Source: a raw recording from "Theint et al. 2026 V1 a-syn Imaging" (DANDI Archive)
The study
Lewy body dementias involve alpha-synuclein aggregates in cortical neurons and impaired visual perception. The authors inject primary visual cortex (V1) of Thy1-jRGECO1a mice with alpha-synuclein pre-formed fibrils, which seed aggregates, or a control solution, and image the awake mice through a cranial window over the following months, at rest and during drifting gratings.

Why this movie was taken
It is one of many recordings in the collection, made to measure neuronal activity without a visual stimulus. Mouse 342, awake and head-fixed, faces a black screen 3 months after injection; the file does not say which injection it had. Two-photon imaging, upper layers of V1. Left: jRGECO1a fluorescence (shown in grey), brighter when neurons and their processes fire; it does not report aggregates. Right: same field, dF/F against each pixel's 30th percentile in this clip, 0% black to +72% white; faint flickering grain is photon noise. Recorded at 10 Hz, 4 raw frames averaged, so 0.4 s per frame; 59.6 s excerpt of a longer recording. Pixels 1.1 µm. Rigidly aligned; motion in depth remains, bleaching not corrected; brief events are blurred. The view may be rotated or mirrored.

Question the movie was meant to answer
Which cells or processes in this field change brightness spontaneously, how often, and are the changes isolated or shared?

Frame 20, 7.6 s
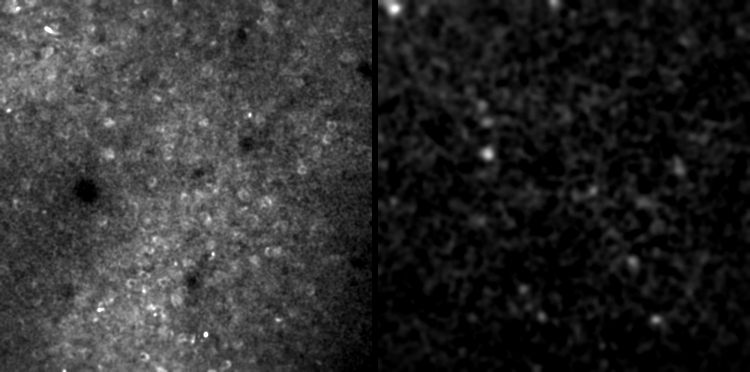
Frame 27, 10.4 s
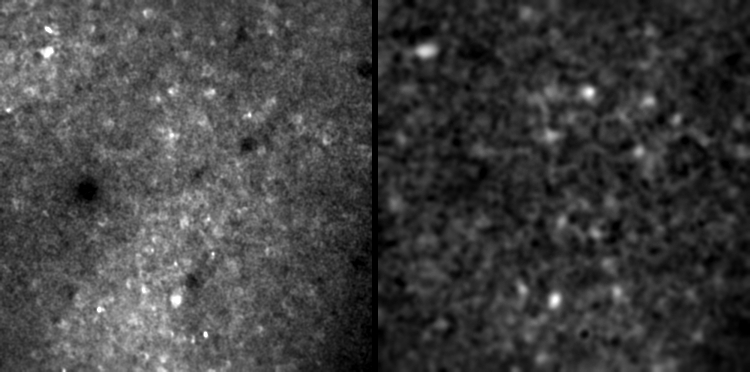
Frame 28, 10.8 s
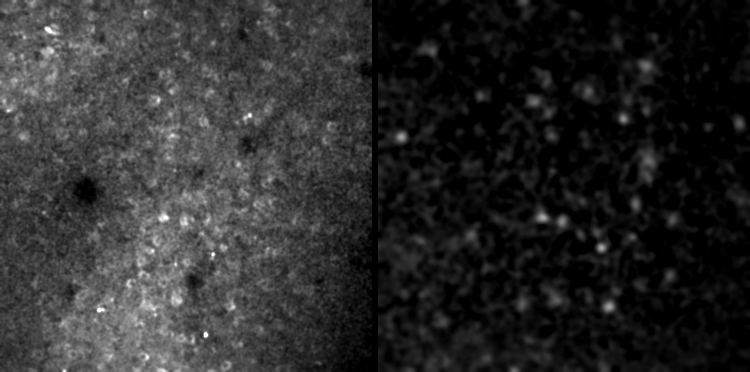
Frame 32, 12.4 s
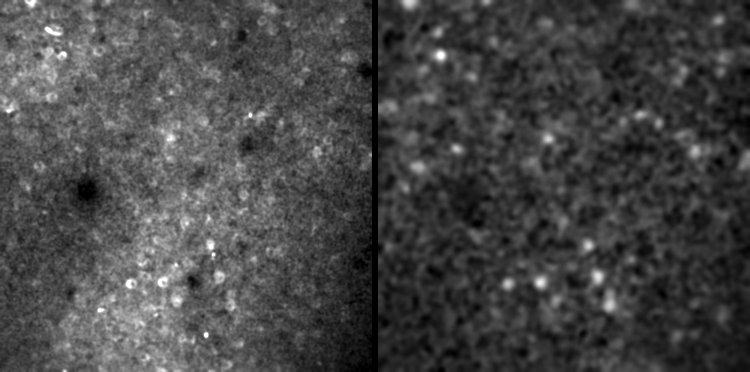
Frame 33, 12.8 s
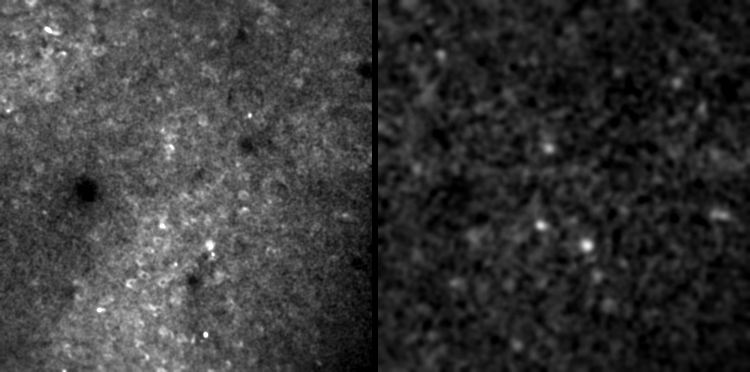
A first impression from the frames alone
A soma next to a persistent speck brightens repeatedly through the movie. Seen: a spot at one place is raised at 4.8, 12.4–12.8, 13.6, 25.2, 42.4, 50.8 and 56.0 s. The notes treat these mostly as separate bursts and do not link them. Another repeatedly active soma, at the lower edge, also has a steady speck nearby. Inference: the cell may be unusually active and contain, or sit beside, indicator-loaded lysosomes or lipofuscin. A bright speck shifting slightly would also brighten pixels beside it, mimicking recurrence. The specks are not known to be alpha-synuclein, which this indicator does not report.

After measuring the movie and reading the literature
A busy neuron beside an unrelated bright speck
One nerve cell in a mouse's visual cortex really did brighten about eleven times in a minute beside a steady bright speck, but across five recordings cells next to such specks were not reliably busier than others, so nothing here links the speck to the activity.

Two tests that the claim needs could not be run: decay shape at the original 10 Hz, and stains for lysosomes or alpha-synuclein. A third, event rate against distance to specks, was run and did not support it.

What is seen is one busy neuron. A filled cell body brightens in all eight frames checked, by 35-80%, and barely differs after subtracting surrounding neuropil. It crosses 25% eleven times in the minute, or six times at 35-40%, with no matching dips. Fourteen of 149 in-focus sites are at least as busy, itself included, against a median of three events. It is therefore active but not exceptional. Its average rise and fall resemble those of other cells.

A speck lies 10.4 µm away and stays put. Its core rises 0.1% when the soma rises 48%, although saturation could hide a small change. In event frames it is displaced by about 0.1 px, a nominally significant difference (p about 0.03), so motion is not entirely absent. Yet eleven of eleven events survive removal of speck position, and half a pixel would change the soma by under 1%. Field sharpness, a rough measure of focus, is unrelated to the events.

The same field was also recorded with gratings; there the cell had 13 events and the speck was still present. This is one cell in two recordings.

The biological suggestion was that specks mark unusually active cells. Loose definitions of a speck favoured this, strongly in mouse 342 and also in mouse 271, but they counted bright parts of active somata. With compact static specks, adjacent cells were not significantly busier in any of five movies. After matching for baseline prominence, the main movie was marginally positive (p=0.049), mouse 627 went the opposite way (p=0.011), and 78 adjacent sites pooled showed nothing (p=0.63). Four in-focus sites in the main movie were busier (p=0.025), but the grating recording gave 4.62 v 4.63. Samples are small and three movies share a mouse, so a weak effect remains possible. Specks inside active cells were not tested: twelve of twelve candidate spots rose with their soma. The second pair the reader cited was not adjacent to a strict speck.

The nearest paper opened, PMC4846379, shows that this indicator makes bright, lysosome-marked puncta in V1 neurons; PMC6181368 notes lysosomal accumulation in these mouse lines. That makes a lysosome likely here, but unproven. What is left as new is only a small negative test. The source preprint could not be opened, so whether it treats this is unknown. Verdict: a genuine active neuron, a steady speck, and no supported connection.

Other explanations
1. Lateral speck or image motion mimicking recurrence: about 1%. There is a slight displacement at events (about 0.1 px, p about 0.03), but 11 of 11 events survive regression and the predicted effect is under 1%.
2. Depth motion or field-wide brightening: about 3%. Sharpness of the static field is unrelated to the soma trace (rho -0.055, p=0.50; event 0.764, quiet 0.768); correlation with neuropil is 0.15 and with the field median 0.20. The 12.4 s event did fall in a wider burst (7.3% of sites active, median 2.7%). Depth cannot be measured directly in one plane.
3. Cells beside specks are unusually active: about 4%. Strict specks, adjacent v far mean events: main 3.58 v 2.96 (n=19), gratings 3.50 v 3.22 (24), other plane 2.22 v 2.53 (18), mouse 627 1.27 v 1.51 (11), mouse 271 4.67 v 3.34 (6); none significant. Baseline-matched: main +0.114 (p=0.049), gratings +0.020 (0.61), other plane -0.019 (0.76), mouse 627 -0.207 (0.011, opposite sign), mouse 271 +0.130 (0.24).
4. Cells containing an inert speck are more active: largely untested. My loose definition gave on-speck 5.36 v far 2.34 events in main, with a similar pattern in four other movies, but the compact bright spots I could pair with active somata rose as much as the soma or more (12 of 12, ratio 1.05-1.59), so they look like bright parts of the soma rather than inert specks. Separating true inclusions needs finer images.
5. Lipofuscin or alpha-synuclein: not testable in one colour channel; the latter is not reported by this indicator and the injection is not stated.

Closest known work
Nearest: PMC4846379 (opened, passages). In V1, jRGECO1a forms bright puncta that co-localise with LAMP-1; in vivo, puncta ROIs had 90% higher baseline and 20% lower peak dF/F than the surrounding soma (10 cells, 39 puncta). Same: bright spots with this indicator in V1. Differs: those puncta are inside somata and still respond, while this speck is 10 µm from the soma centre and shows no rise (with saturation); the passages read do not relate event rate to puncta. Left as new: only a small negative test of activity against distance to specks.
PMC6181368 (opened, passage): Thy1-jRGECO1a lines accumulate indicator in lysosomes and background rises. Same indicator and promoter; no activity-near-puncta test in the passage.
PMC8643497 (opened, passages): increased spontaneous activity in layer 2/3 somatosensory neurons nine months after striatal fibrils. Differs in area, time and lack of specks.
PMC8376248 (opened, passages): some awake mouse V1 neurons are active again in later recordings. Same idea of a repeatedly active subset; differs in method and time span.
PMC8651654 (not opened, abstract): persistent aberrant activity in Alzheimer model mice.

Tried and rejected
Tests the claim needs: (a) soma and speck traced separately: done; (b) motion regression: done, events remain; (c) event rate against speck distance: done, not reproducible; (d) decay at 10 Hz: cannot be run, only 0.4 s averages are available; (e) lysosome and phosphorylated alpha-synuclein stains: cannot be run.
Rejected: a loose speck definition that favoured the claim (adjacent within 12 µm 4.85 v 2.50, p about 1e-6 in main, similar in two other movies of this mouse; a check, adjacent 3.45 v 2.34 in main, p=0.09, whole-pattern shift p=0.02; gratings 3.90 v 2.56, shift p=0.002; other plane 3.07 v 2.26, shift p=0.005; mouse 271 4.41 v 2.98, shift p=0.001; mouse 627 2.00 v 1.55, shift p=0.10). It counted bright parts of active somata, and event count follows baseline prominence (rho 0.37-0.55). The strict rule was chosen after seeing this, and by design drops spots over active pixels, so it cannot test specks inside active cells.
Also set aside: the a check jitter p of 0 for mouse 271 in-focus sites, which is undefined (n=2).
Adjacent sites per movie are 6 to 24, and three of the five movies are from mouse 342 (two of one field), so they are not independent animals.
Projection, averaging, excerpting: traces used single frames, not projections. Averaging four raw frames blurs decay and may merge brief events; it cannot create an eleven-fold recurrence. The percentile baseline and the 25% threshold set the exact count. A 59.6 s excerpt may have caught the cell in a busy minute; display saturation limits the speck trace.

